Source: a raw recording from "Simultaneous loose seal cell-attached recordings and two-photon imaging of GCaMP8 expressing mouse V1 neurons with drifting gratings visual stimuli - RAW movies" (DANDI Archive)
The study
The authors express jGCaMP8 calcium sensors by AAV (synapsin promoter) in layer 2/3 of mouse primary visual cortex. In lightly anaesthetised mice they combine two-photon imaging with loose-seal recording of one neuron's action potentials, to test how quickly and reliably fluorescence reports spikes.

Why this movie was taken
It is one of many such recordings, not selected for what it shows. The sensor is jGCaMP8m (brighter as calcium rises with firing); depth about 87 µm. Top panel: fluorescence of cell bodies and neuropil, fixed contrast. Bottom panel: same field as dF/F against each pixel's 25th percentile in the clip (black -13.2%, white +72.3%). The pipette-recorded cell, a putative interneuron, is about 14% from the left and 58% from the top of each panel; its electrical trace is not shown. Full-field gratings (1 Hz) drifted at 1.8-3.8 s (360°), 5.9-7.9 (180°), 9.9-11.9 (360°), 14.0-16.0 (90°), 18.1-20.1 (315°), and 22.1-24.1, 26.2-28.2 and 30.3-32.2 (all 45°). The clip covers 0-32.8 s in 198 frames, each averaging 20 raw frames acquired at 120 Hz (about 0.17 s), so single-spike timing is blurred. Pixels 0.42 µm; lightly smoothed; no motion or bleaching correction.

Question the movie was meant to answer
Does fluorescence change in the recorded cell, other cell bodies or neuropil, and how does any change relate in time to the gratings or to spiking?

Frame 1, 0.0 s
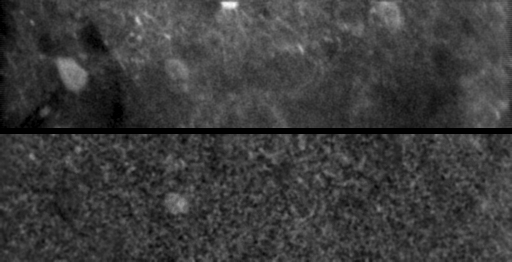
Layer 2/3 of visual cortex is a network of excitatory pyramidal cells and inhibitory interneurons, whose axons, dendrites and synapses form the hazy neuropil between the cell bodies. A spike opens voltage-gated calcium channels, calcium enters, and jGCaMP8m brightens until buffers and pumps clear it. In other work this sensor rises within milliseconds and decays over roughly a hundred milliseconds or more, so sustained brightness usually means repeated firing. Drifting gratings should drive pyramidal cells selectively by direction, whereas many interneurons are more broadly tuned and fire fast, with small calcium steps per spike.

No grating is on yet, so this frame samples ongoing activity. The recorded putative interneuron is evenly bright in raw fluorescence yet sits near or slightly below its dF/F baseline. Its brightness could reflect strong expression or tonic calcium from steady firing, and one frame cannot separate these. The dimmer neuron to its right has its whole soma raised in dF/F, so it probably fired spontaneously just before or as the clip began. The neuropil shows only fine speckle, mostly photon noise, with no coordinated population event. The dark, sharply bounded bands near the recorded cell are probably blood vessels or their shadows, which lack sensor.

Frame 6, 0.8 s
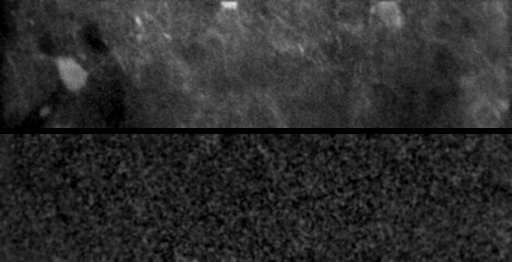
The neuron to the right of the recorded cell is clearing the calcium from its spontaneous firing. Its soma is still raised at 0.2 s, barely above background at 0.3 s, and has since merged with the neuropil. A fall over about 0.2-0.3 s, with no renewed rise, fits a brief burst or a few spikes followed by silence, as buffers and pumps remove calcium and the sensor releases it. That the soma nearly disappears at rest shows how dim jGCaMP8m is at low calcium.

Small neurites stay active without any soma following: a spot at the lower field edge brightens at 0.5-0.7 s and a short process flashes at 0.7 s, both largely gone by 0.8 s. These are probably axonal or dendritic calcium events, though slight tissue movement could contribute. The neuropil as a whole dips and recovers weakly, then is low again, with no sustained population event. The recorded interneuron holds steady, so no clear change in its firing is resolved before the first grating.

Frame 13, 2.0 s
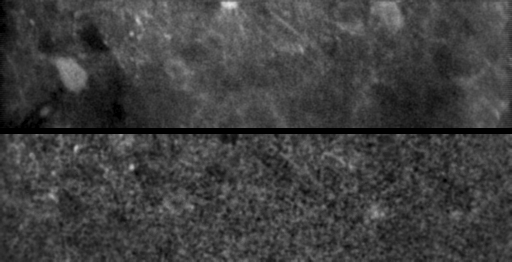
Visual drive has probably just reached the local network, but it lands on a recovery that had already begun. The neuropil sinks to a trough at 1.5 s, about 7% below baseline, turns upward at 1.7 s just before the grating, and climbs fastest after onset, to about 8% above baseline at 2.0 s. The steep part fits thalamic and cortical input making many axons and dendrites active together, with a few puncta standing out; the early part must be spontaneous. The soma to the right of the recorded cell is rising too, and a patch right of centre suggests that other cells are joining in. One frame does not establish a sustained response.

Before the grating, activity was sparse. At 1.0 s a neuron in the upper half of the field, just right of centre, lit as a ring, as expected when the sensor is kept out of the nucleus, and faded by 1.2 s, consistent with one or a few spikes. A neurite segment beside it was then brighter, so it probably had its own calcium event. The recorded interneuron shows no clear rise and is now darker than the surrounding neuropil in dF/F.

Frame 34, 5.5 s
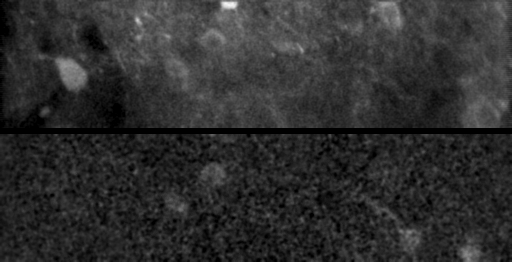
The network moves from diffuse, grating-period activity to firing in a few identifiable neurons. The neuropil is raised throughout the grating, at roughly 9-14% from 2.2 s to 3.8 s, then falls to low levels by 4.3 s after the drift stops. This supports visual drive to many fine processes, though one trial cannot exclude a spontaneous fluctuation.

The soma right of the recorded cell stays above the neuropil from 2.2 s to the end of the interval, outlasting the grating, so it probably fires repeatedly. A neuron at the upper right corner rises at 3.3-3.8 s, late in the grating. With the screen still, a neuron at the lower right edge is strongly active from 4.3 s, peaks near 4.8 s and is still raised at 5.5 s, longer than one transient should last. The ring-shaped neuron seen at 1.0 s lights again at 4.7 s. By 5.5 s a different neuron in the upper middle and another at lower right have joined. The latter's attached dendrite lights too, probably through back-propagating spikes. This staggered firing could be spontaneous or an after-response.

The recorded interneuron shows no clear rise. The tissue jolts at 5.0-5.3 s, so the patchy dF/F then is movement, not calcium.

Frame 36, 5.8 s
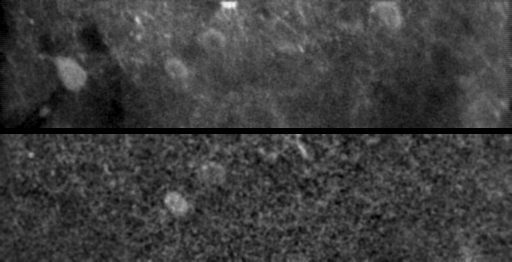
The population is handing over: neurons that fired between gratings are clearing calcium while another fires anew. The soma right of the recorded cell, weakly raised at 5.5 and 5.7 s, jumps at 5.8 s and shows a clear ring in raw fluorescence, so it probably fired several spikes within one frame. Meanwhile the lower-right neuron and its dendrite fade almost completely by 5.7 s, consistent with a brief burst followed by clearance. Its neighbour at the edge declines more slowly, and the upper-middle neuron starts to fade after 5.7 s.

The neuropil also brightens across the field at 5.8 s, and a neurite near the upper edge flashes. The second grating starts at 5.9 s, so this frame's averaging window may barely include its onset, leaving little time for retinal and thalamic delay. A spontaneous input volley is therefore at least as likely as a visual response, and slight tissue movement may sharpen some processes. The recorded interneuron shows no clear rise.

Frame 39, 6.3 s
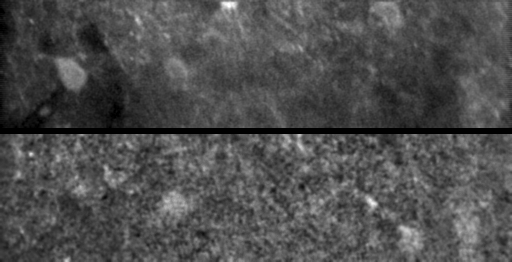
The second grating has begun, and two responses with different timing appear. The lower-right neuron that had gone quiet fires again at 6.0 s, about 0.1 s after onset. Its soma, a long dendrite and a fainter process on the other side light within one frame, as back-propagating spikes would produce, though the order is unresolved. It dims slightly through 6.2 and 6.3 s, so this was probably a short burst. Its earlier firing without a grating means the timing may be coincidence. By 6.3 s most of the dendrite has faded but one spot persists, perhaps local synaptic calcium.

The neuropil is low at 6.0 s and rises broadly by 6.3 s, to about 16% above baseline, a better candidate for visual drive than the brief 5.8 s rise. A neuron near the right edge, just above the one that fired at 4.3-5.5 s, begins to brighten with it. The soma right of the recorded cell does not clear: it holds near 30% and climbs further at 6.3 s, well above the neuropil, so it probably keeps firing. The recorded interneuron shows no rise beyond that of the neuropil.

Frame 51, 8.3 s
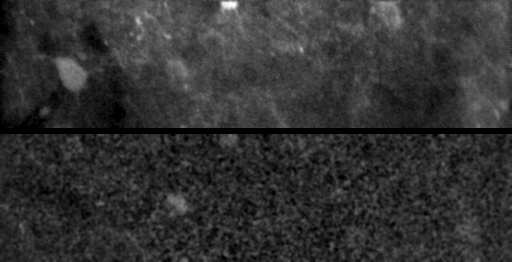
The network is held up by the grating, then loses its drive when the grating stops. The neuropil peaks at 6.7 s, near 19% above baseline, settles to a plateau of about 13% for the rest of the grating and falls to about 1% by 8.3 s, 0.4 s after offset. This repeats the drop after the first grating and strengthens the case for visual drive; the plateau shows no clear one-second rhythm.

The right-edge neuron that began to brighten at 6.3 s, which lies just above the edge cell active at 4.3-5.5 s, is strong at 6.7 s, weaker at 7.0-7.3 s and strong again at 7.5-7.7 s. That spacing of roughly 0.8 s is near the 1 Hz drift and could reflect simple-cell-like, phase-dependent firing, although two peaks could be coincidence. The upper-middle neuron is also raised at 6.7 and 7.5-7.7 s.

The neuron right of the recorded cell stays raised throughout and is still visible at 8.3 s, so it probably fires repeatedly with little cycle-locking. The bright neuron cut off by the upper edge is raised too. A punctum seen at 7.7 s is probably a bouton or spine. The recorded interneuron shows no clear rise.

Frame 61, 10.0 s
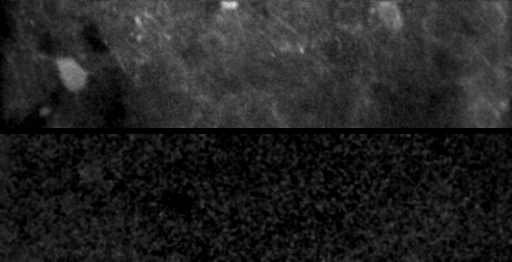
The network falls from scattered firing into near-silence while the recorded interneuron fires. The soma right of the recorded cell is raised at 8.3 s, barely visible at 8.7 s, and darker than its surroundings by 9.7-10.0 s. Its repeated firing has stopped, and it now sits below a baseline that this firing probably inflated. At 8.7 s a compact spot right of centre flashes, with nearby neurites and the cycling right-edge neuron weakly raised. Most fade by 8.8-9.2 s, as expected for brief calcium events between gratings.

The recorded interneuron now shows its first clear rise: its whole soma goes from about 5% below baseline at 8.3-8.5 s to 7-9% above it at 9.0-9.3 s, with a lower process lit at 9.0 s, and is back near baseline by 9.5 s. The surrounding neuropil is low, so contamination is unlikely. The pipette counted 14 spikes between 8 and 9 s, against 2 in the second before, so this is calcium from a real rate increase outside any grating.

The neuropil drops further from 9.5 to 10.0 s, perhaps an anaesthesia-related down state. The third grating began about 0.1 s ago, probably too recently for a visible response.

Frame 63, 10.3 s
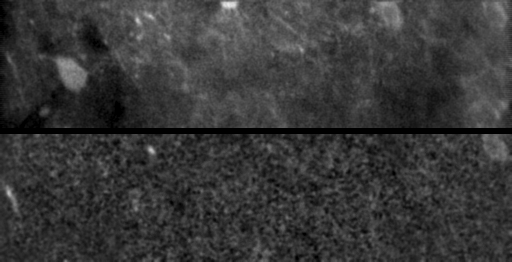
The third grating has probably begun to drive the network out of its near-silent state. The neuropil recovers across the field by 10.2 s and stays up at 10.3 s, roughly 0.3-0.4 s after onset. This is the third rise soon after a grating starts, which favours visual input, although spontaneous recovery from the 10.0 s trough could contribute.

The neuron at the upper right corner is faintly raised at 10.2 s and clearer at 10.3 s. A build-up over two frames fits calcium adding up over several spikes. This grating repeats the first direction, and the same neuron also brightened late in that first 360° grating, at 3.3-3.8 s, but not in the 180° one. That hints at direction preference; two trials with different delays cannot show it.

Individual fine processes take turns: a thin neurite in mid-field lights at 10.2 s and is gone by 10.3 s, when a neurite at the left edge and a punctum above and to the right of the recorded cell flash. These are probably brief axonal or dendritic calcium events. The recorded interneuron shows no clear rise, although the pipette counts 10 spikes between 10 and 11 s against 4 in the second before. So moderate rate changes can pass unseen with this sensor and averaging.

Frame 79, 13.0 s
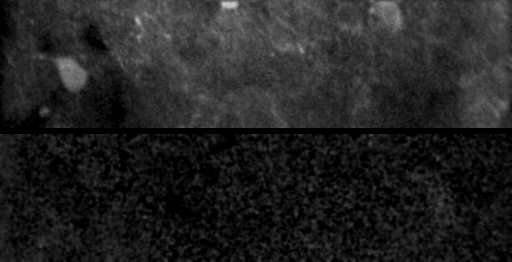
The third grating drives a modest rise in synaptic and dendritic activity that comes in two waves. The neuropil peaks at 10.8-11.0 s, about 0.9 s after onset, falls to near baseline by 11.3-11.7 s with the grating still on, and rises again at 11.8-12.0 s. The second wave comes about one drift cycle after the first, so phase-dependent input is possible. The neuron right of centre that lit as a ring at 1.0 and 4.7 s is raised at 10.8-11.2 s and again, more strongly, at 11.8-12.0 s, probably two short bursts in step with these waves. The upper-right-corner neuron fades after 10.5 s, as expected after brief firing.

After offset the field is low by 12.2 s, with only small neurites and puncta standing out until a process on the upper right flashes at 12.7 s. By 13.0 s activity drops sharply everywhere, more than a second after the stimulus. The fine structure of the tissue is unchanged in raw fluorescence, so this is more likely a network down state than movement. The recorded interneuron dips with its surroundings and does not stand out, in keeping with only 3 spikes counted between 12 and 13 s.

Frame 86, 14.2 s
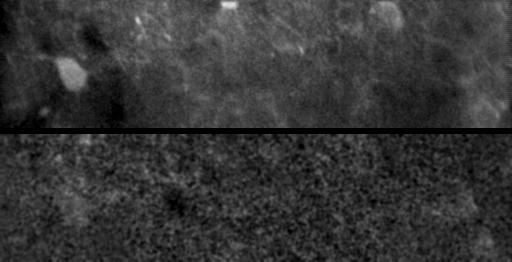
The recorded interneuron now gives its largest calcium rise so far, beginning before the fourth grating could have driven it. Its whole soma and an adjoining process brighten within one frame at 13.8 s, from about 6% below baseline at 13.5 s to 9% above it, and continue to 12-13% at 14.0-14.2 s. The surrounding neuropil was still low at the start, so contamination is unlikely. The pipette counted 17 spikes between 13 and 14 s after only 3 in the previous second, so this is a genuine burst or rate increase. The small dF/F rise for so many spikes fits the cell's high resting fluorescence and the small calcium steps expected in interneurons.

A neuron near the lower right corner fires in the same frame, lighting as a ring, and has mostly cleared by 14.2 s. It lies beside, but is distinct from, the two edge cells active earlier. A shared spontaneous input, such as the start of an up state after the trough, could recruit both, but one coincidence does not show coupling.

The neuropil recovers slightly from 13.8 s and rises broadly at 14.2 s, about 0.2 s after onset, so spontaneous recovery and visual drive may overlap. The neuron right of the recorded cell stays below baseline, so probably silent.

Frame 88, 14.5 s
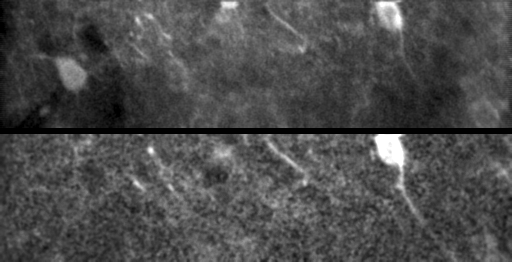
The fourth grating, at a new direction (90°), is now accompanied by the strongest single-cell response so far. A neuron at the upper edge, right of centre, is at baseline at 14.2 s, strongly raised at 14.3 s and at the top of the dF/F scale by 14.5 s, so it is probably still firing a burst. Its dendrite brightens first near the soma, then much farther out. Back-propagating spikes cross this distance in milliseconds, so the lengthening probably reflects distal calcium summing to visibility. The timing, about 0.3 s after onset, fits visual drive; the cell showed no burst in the earlier gratings, which would fit a preference for this direction, but one trial cannot show it.

The neuropil rises broadly too, the neuron right of the recorded cell comes back up from its silence, and a separate mid-field neurite brightens along its length. Short segments nearer the recorded cell light at the same time, probably with calcium of their own. The recorded interneuron stays about 13-15% above baseline, but the neuropil has caught up with it, so it no longer stands out. Its 13.8 s event is decaying, or being replaced by background glow, rather than being renewed by the grating.

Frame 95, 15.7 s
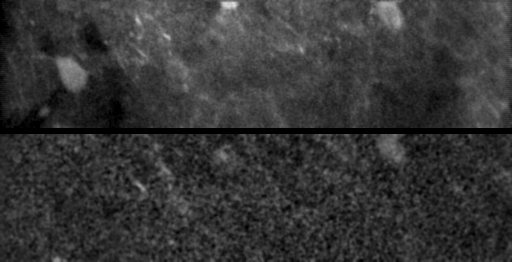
The upper-edge neuron ends its burst and spends the rest of the grating clearing calcium. Its soma stays at the top of the scale through 14.7 s, then declines smoothly, losing about half its signal in 0.4-0.5 s, and is still raised at 15.7 s. Its dendrite is nearly dark by 14.8 s, having lost about half its signal within one frame, as expected in a thin process whose high surface-to-volume ratio speeds extrusion; the smaller signal also drops from view sooner. The cell does not fire again one drift cycle later, so it gives no evidence of cycle-locking.

Other cells take over at 15.2-15.3 s. A compact spot with a soft soma beside it brightens strongly near the upper edge, a little above the upper-middle neuron, which itself stays at neuropil level. The lower-right neuron lights with its dendrite, and the neuron right of the recorded cell rises to about 30%. The first two are largely cleared by 15.5 s, suggesting brief firing. The neuropil also rises modestly then, about 0.7 s after its earlier peak, so shared phase-dependent input is possible.

By 15.7 s the neuropil has dropped with the grating still on, perhaps through adaptation, inhibition or drift phase. The recorded interneuron shows no clear rise.

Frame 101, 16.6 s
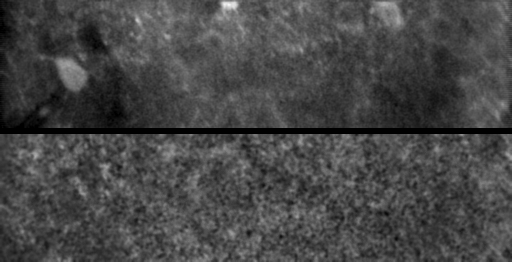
The local network goes quiet before the grating ends, then becomes broadly active without it. The neuropil reaches a low point around 16.0 s, starts to recover by 16.3 s and is raised across the field at 16.5-16.6 s, to about 12%, roughly half a second after offset. The earlier gratings were followed by falls, so this rise does not follow a simple on-off rule. A spontaneous up state or post-inhibitory rebound seems likely; a visual off-response is possible but would be rather late.

No soma fires strongly with this rise, apart from a faint glow at the right edge, so it probably reflects many weakly active axons and dendrites. The upper-edge neuron's tail is still about 9% above the neuropil at 16.3 s, roughly 1.7 s after its burst ended, and is hidden only when the neuropil rises around it. That is long for jGCaMP8m, so a large calcium load or a few late spikes may have prolonged it beyond simple clearance. Puncta flash singly at 15.8 and 16.3 s, probably boutons or spines. The recorded interneuron shows no clear rise.

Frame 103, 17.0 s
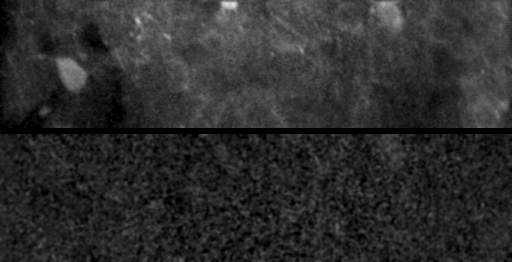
The broad activity that appeared after the fourth grating collapses within about 0.3 s. The neuropil is already lower at 16.8 s and is below baseline by 17.0 s, almost a second after offset. If many axons and dendrites stopped together, calcium clearance and sensor unbinding could produce a fall this fast. A brief up state giving way to a down state is therefore plausible; troughs at 10.0 and 13.0 s were deeper still. The fine structure of the tissue holds its place and sharpness in raw fluorescence through the drop, so movement is an unlikely cause.

As the neuropil falls away, the upper-edge neuron that burst during the grating becomes visible again, about 8% above its surroundings. This faint glow is probably the last of its slow calcium tail, more than two seconds after the burst.

The recorded interneuron shows no calcium rise and does not stand out from the trough. No other soma clearly fires.

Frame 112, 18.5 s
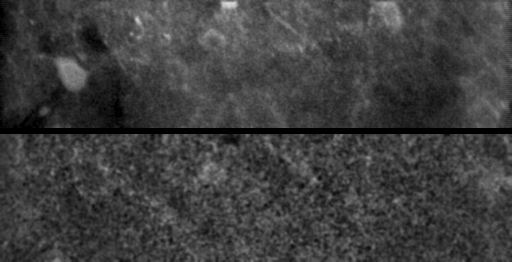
Before the fifth grating, a neuron at the right edge fires strongly and probably spontaneously. Its soma is faint at 17.3 s and bright at 17.5 s, with processes lit on either side, probably dendrites carrying back-propagating spikes. Those processes are dark by 17.6 s, again consistent with faster clearance from thin dendrites. The soma dims at 17.6 s but brightens again at 17.8 s before fading through 18.3 s, so it fired at least twice, and its slower decline is not clearance alone.

The recorded interneuron rises weakly across its soma at 17.5-17.8 s, to about 7%, and is back near baseline by 18.0 s. The pipette counted 15 spikes between 17 and 18 s, against 6 before and 3 after. As at 13.8 s, this burst coincides with another cell firing between gratings, so shared spontaneous drive is plausible, but unproven. A cluster of branched fragments right of centre flashes at 18.0 s, probably local dendritic or axonal activity.

By 18.5 s, about 0.4 s after onset, the neuropil is up broadly and the upper-middle neuron with it, fitting visual drive. The recorded cell shows no onset response, and the neuron to its right appears silent.

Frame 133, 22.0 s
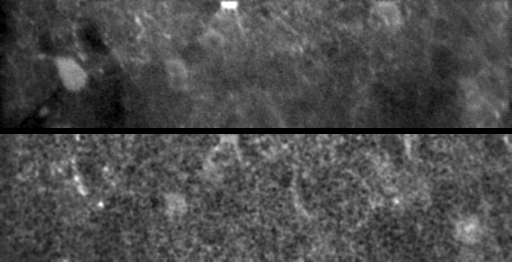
The network follows the fifth grating throughout, falls quiet when it ends, then becomes broadly active before the sixth could drive it. The neuropil holds near 9% from 18.6 s, creeps up to 12-15% by 19.3-20.2 s, and drops to about 2% by 20.5 s, within 0.4 s of offset. This sustained on-off course is good evidence of visual drive. The neuron right of the recorded cell joins late, reaching about 32% at 20.2 s. Near the upper right, another lights as a ring with a descending process at 20.3 s, a late response or spontaneous firing.

A second neuron abutting the recorded interneuron's upper margin, with a process running upward, brightens from 18.6 s to 20.2 s. The recorded soma stays near baseline, so it looks dark beside this neighbour and the raised neuropil, in keeping with only 3 and 2 spikes counted in these two seconds.

The recorded interneuron then rises to about 11% at 21.3 s and 12-15% at 21.8-22.0 s, though by then the neuropil has risen too. The pipette counted 17 spikes between 21 and 22 s. By 22.0 s several cells are active: the bright upper-edge cell with two dendrites, the neuron right of the recorded cell and a right-edge neuron that last fired during the second grating. A spontaneous up state probably recruits them together.

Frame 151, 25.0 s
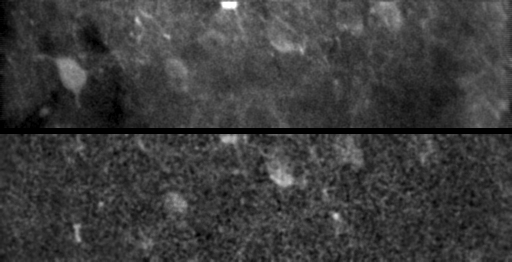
The sixth grating (45°) arrives in a network that is already active, so onset adds little: the neuropil is about 15% up at 22.0-22.2 s, eases to 11% by 22.8 s, peaks near 19% at 23.3 s and stays at 10-15% past offset until 24.8 s, before falling to 6% at 25.0 s. This activity outlasts the stimulus and fits a prolonged up state at least as well as visual drive.

Different cells join in turn. A long oblique neurite lights at 22.5 s. The cup-shaped soma right of centre, the cell that rang at 1.0 s, fires strongly at 23.0-23.3 s and again near 24.1 and 24.8-25.0 s. A lower-edge neuron is brightest at 23.3 s and still raised at 24.8 s, and a right-edge neuron peaks at 23.5-23.7 s. A neuron near the upper edge lights as a ring at 24.7-24.8 s. The neuron right of the recorded cell and the bright upper-edge cell stay raised throughout, probably firing repeatedly.

The recorded interneuron reaches about 14% at 23.8 s, only just above the neuropil, although the pipette counted 17 spikes between 23 and 24 s against 3 before and after; neuropil glow nearly hides this burst. At 25.0 s its lower process flashes, probably local calcium, since the surrounding structure has not moved.

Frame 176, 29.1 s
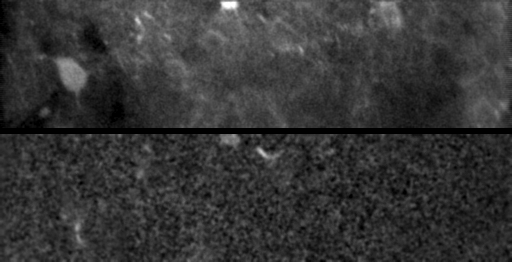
The network moves through brief bursts in different neurons around the seventh grating, which repeats 45°, while the recorded interneuron becomes unusually active. Before onset, at 25.5-26.0 s, the neuropil rises broadly, the bright upper-edge cell's dendrites light and a neuron near the upper edge fires, fitting a spontaneous up state. At 26.3 s another neuron on the right lights with processes on both sides, probably a burst with back-propagating spikes; only about 0.1 s after onset, this is probably spontaneous. It has cleared by 27.0 s. The neuropil is moderately raised during the grating and falls after offset. The neuron right of the recorded cell peaks near 40% at 27.7 s and is back to neuropil level by 28.5 s. The bright upper-edge cell stays raised throughout.

The recorded interneuron rises to about 16% at 27.3-27.5 s, late in the grating, and again to 15% at 28.7 s, when the neuropil is near baseline and its soma stands out clearly. The pipette counted 15 and 13 spikes in these two seconds, so both rises report firing. The cup-shaped soma also fires at 28.7-28.8 s. At 29.1 s the interneuron's lower process and a separate bent neurite flash, probably local calcium events.

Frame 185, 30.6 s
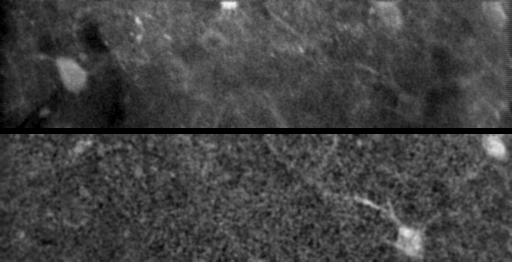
The eighth grating (45°) probably drives the network from quiet into broad activity. The neuropil is low at 30.3 s and raised by 30.6 s, about 0.3 s after onset, as the lower-right neuron fires. Its soma and branching dendrite light together, a strand continuing far across the field, consistent with back-propagating spikes. This cell has also fired without gratings and was quiet at 22.5 s during an earlier 45° grating, so one event shows neither visual drive nor tuning.

A neuron at the upper right corner starts earlier. It is raised weakly at 29.3-29.8 s, fades by 30.0 s, then climbs again at 30.1 s to off scale by 30.3 s, too early for visual drive, and is clearing by 30.6 s. It had also brightened in both 360° gratings, so firing here before a 45° one argues against reading those as firm tuning.

The recorded interneuron stays 8-12% above baseline from 29.3 to 29.8 s against low neuropil, and returns to baseline by 30.3 s. The pipette counted 10 spikes between 29 and 30 s and 7 in the next second, so this is the tail of its earlier active spell easing toward its usual rate. No onset response follows.

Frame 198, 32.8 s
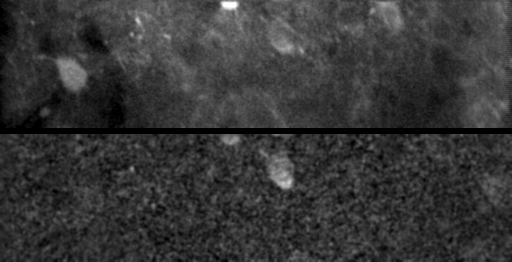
The eighth grating's neuropil rise comes in two waves. It falls to about 3-4% by 31.0-31.3 s, rises again from 31.6 s to about 12% at 31.8-32.0 s while the grating is still on, and continues to 15% at 32.5 s, after offset, before dropping to 3% at 32.8 s. The second wave follows the first by about 1.3 s, so drift-phase input is possible but not close to one cycle.

Two neurites right of centre light strongly at 31.0 s and again at 32.0-32.1 s, about one drift cycle later, which could be cycle-locked calcium. The recorded interneuron's lower process is lit at much the same moments. The lower-right neuron fires again at 31.1 s and clears by 31.6 s. The neuron abutting the recorded interneuron's upper margin then fires strongly at 31.6-32.0 s, its upward process lit, together with a right-edge neuron and a cell at the lower right corner. The cup-shaped soma brightens from 32.1 s, peaks at 32.6 s and is still raised at 32.8 s, and a lower-edge cell lights at 32.5 s.

The recorded interneuron stays at or below neuropil level, with 7 spikes in each second. Across the clip its clear calcium rises match its densest firing, mostly between gratings.

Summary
Layer 2/3 neurons combine visual, local and spontaneous input. Their spikes admit calcium, which jGCaMP8m reports until pumps and buffers clear it; the neuropil pools signals from many axons and dendrites. Here the neuropil rose within about 0.2-0.5 s of onset in six of eight gratings (2.0, 6.3, 10.2-10.3, 14.2, 18.5, 30.6 s) and averaged about 7% higher during gratings than between them. It fell after the first, second, third, fifth and seventh. It also rose without gratings (16.5, 21.5-22.0, 25.5 s), so the sixth and seventh began on raised activity. Visual neuropil responses more reliable than those of somata are known in this layer (PMC5519560). The tissue stayed in place apart from a jolt at 5.0-5.3 s, so the troughs at 10.0, 13.0 and 17.0 s are probably network quiet.

Individual neurons fired sparsely and at different times. The upper-edge neuron burst at 14.3-14.7 s during the 90° grating, and a right-edge neuron at 17.5 s before the fifth. The lower-right neuron lit with its dendrite at 6.0, 15.3 and 30.6 s. The cup-shaped soma fired strongly at 23.2 and 32.6 s. The recorded interneuron stayed bright, with small, brief calcium rises.

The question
Neuropil and other cell bodies clearly change. Neuropil tends to follow the gratings, on top of spontaneous rises. Some somata fire during gratings (14.5 s), others between them (17.5 s). With 45° given three times and 360° twice, no firm tuning emerged; an upper-right-corner cell rose in both 360° gratings but also before a 45° one.

The recorded interneuron rose at 8.8-9.3, 13.8-14.7, 17.5-17.8, 21.3-22.0, 27.3-27.5 and 28.7-29.8 s, and barely above neuropil at 23.8 s. These rises match its densest seconds of firing (13-17 spikes; average about 8). Across the clip, the size of its rise after neuropil correction followed spike count per second (r about 0.7; none of 32 shifted alignments did as well; neuropil alone, about 0). Fluorescence therefore reports its rate changes coarsely, while smaller ones (4 to 10 spikes at 10 s) pass unseen. None of the densest seconds is the first second of a grating. Single-spike timing is hidden by 0.17 s averaging.

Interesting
1. The interneuron fires most between gratings or late in them: the second before a grating held about 10 spikes on average, the first full second within it about 6.5. It may be suppressed at onset, or follow spontaneous drive, since other cells fire with it at 13.8, 17.5 and 28.7 s. Confidence is low with eight trials; repeat gratings with spike-time histograms and shuffled controls.

2. The neuron right of the recorded cell is active at 2.2-8.3 s, mostly low until 21.5 s apart from modest late rises in the fourth and fifth gratings, then active again to 25.5 s and at 27.7 s. It may follow slow changes in excitability or network state. The modulation is clear, the cause unknown; record its membrane potential with local field potential.

3. The upper-edge cell's dendrite loses half its signal within about 0.2 s, its soma in 0.4-0.5 s, with a tail past 17 s. Thin processes probably extrude calcium faster, though weaker dendritic signals and late spikes could mimic this. The right-edge cell does not test it, because its soma fired again at 17.8 s. Confidence is moderate for the difference, low for the mechanism; evoke known spike counts and line-scan both compartments.

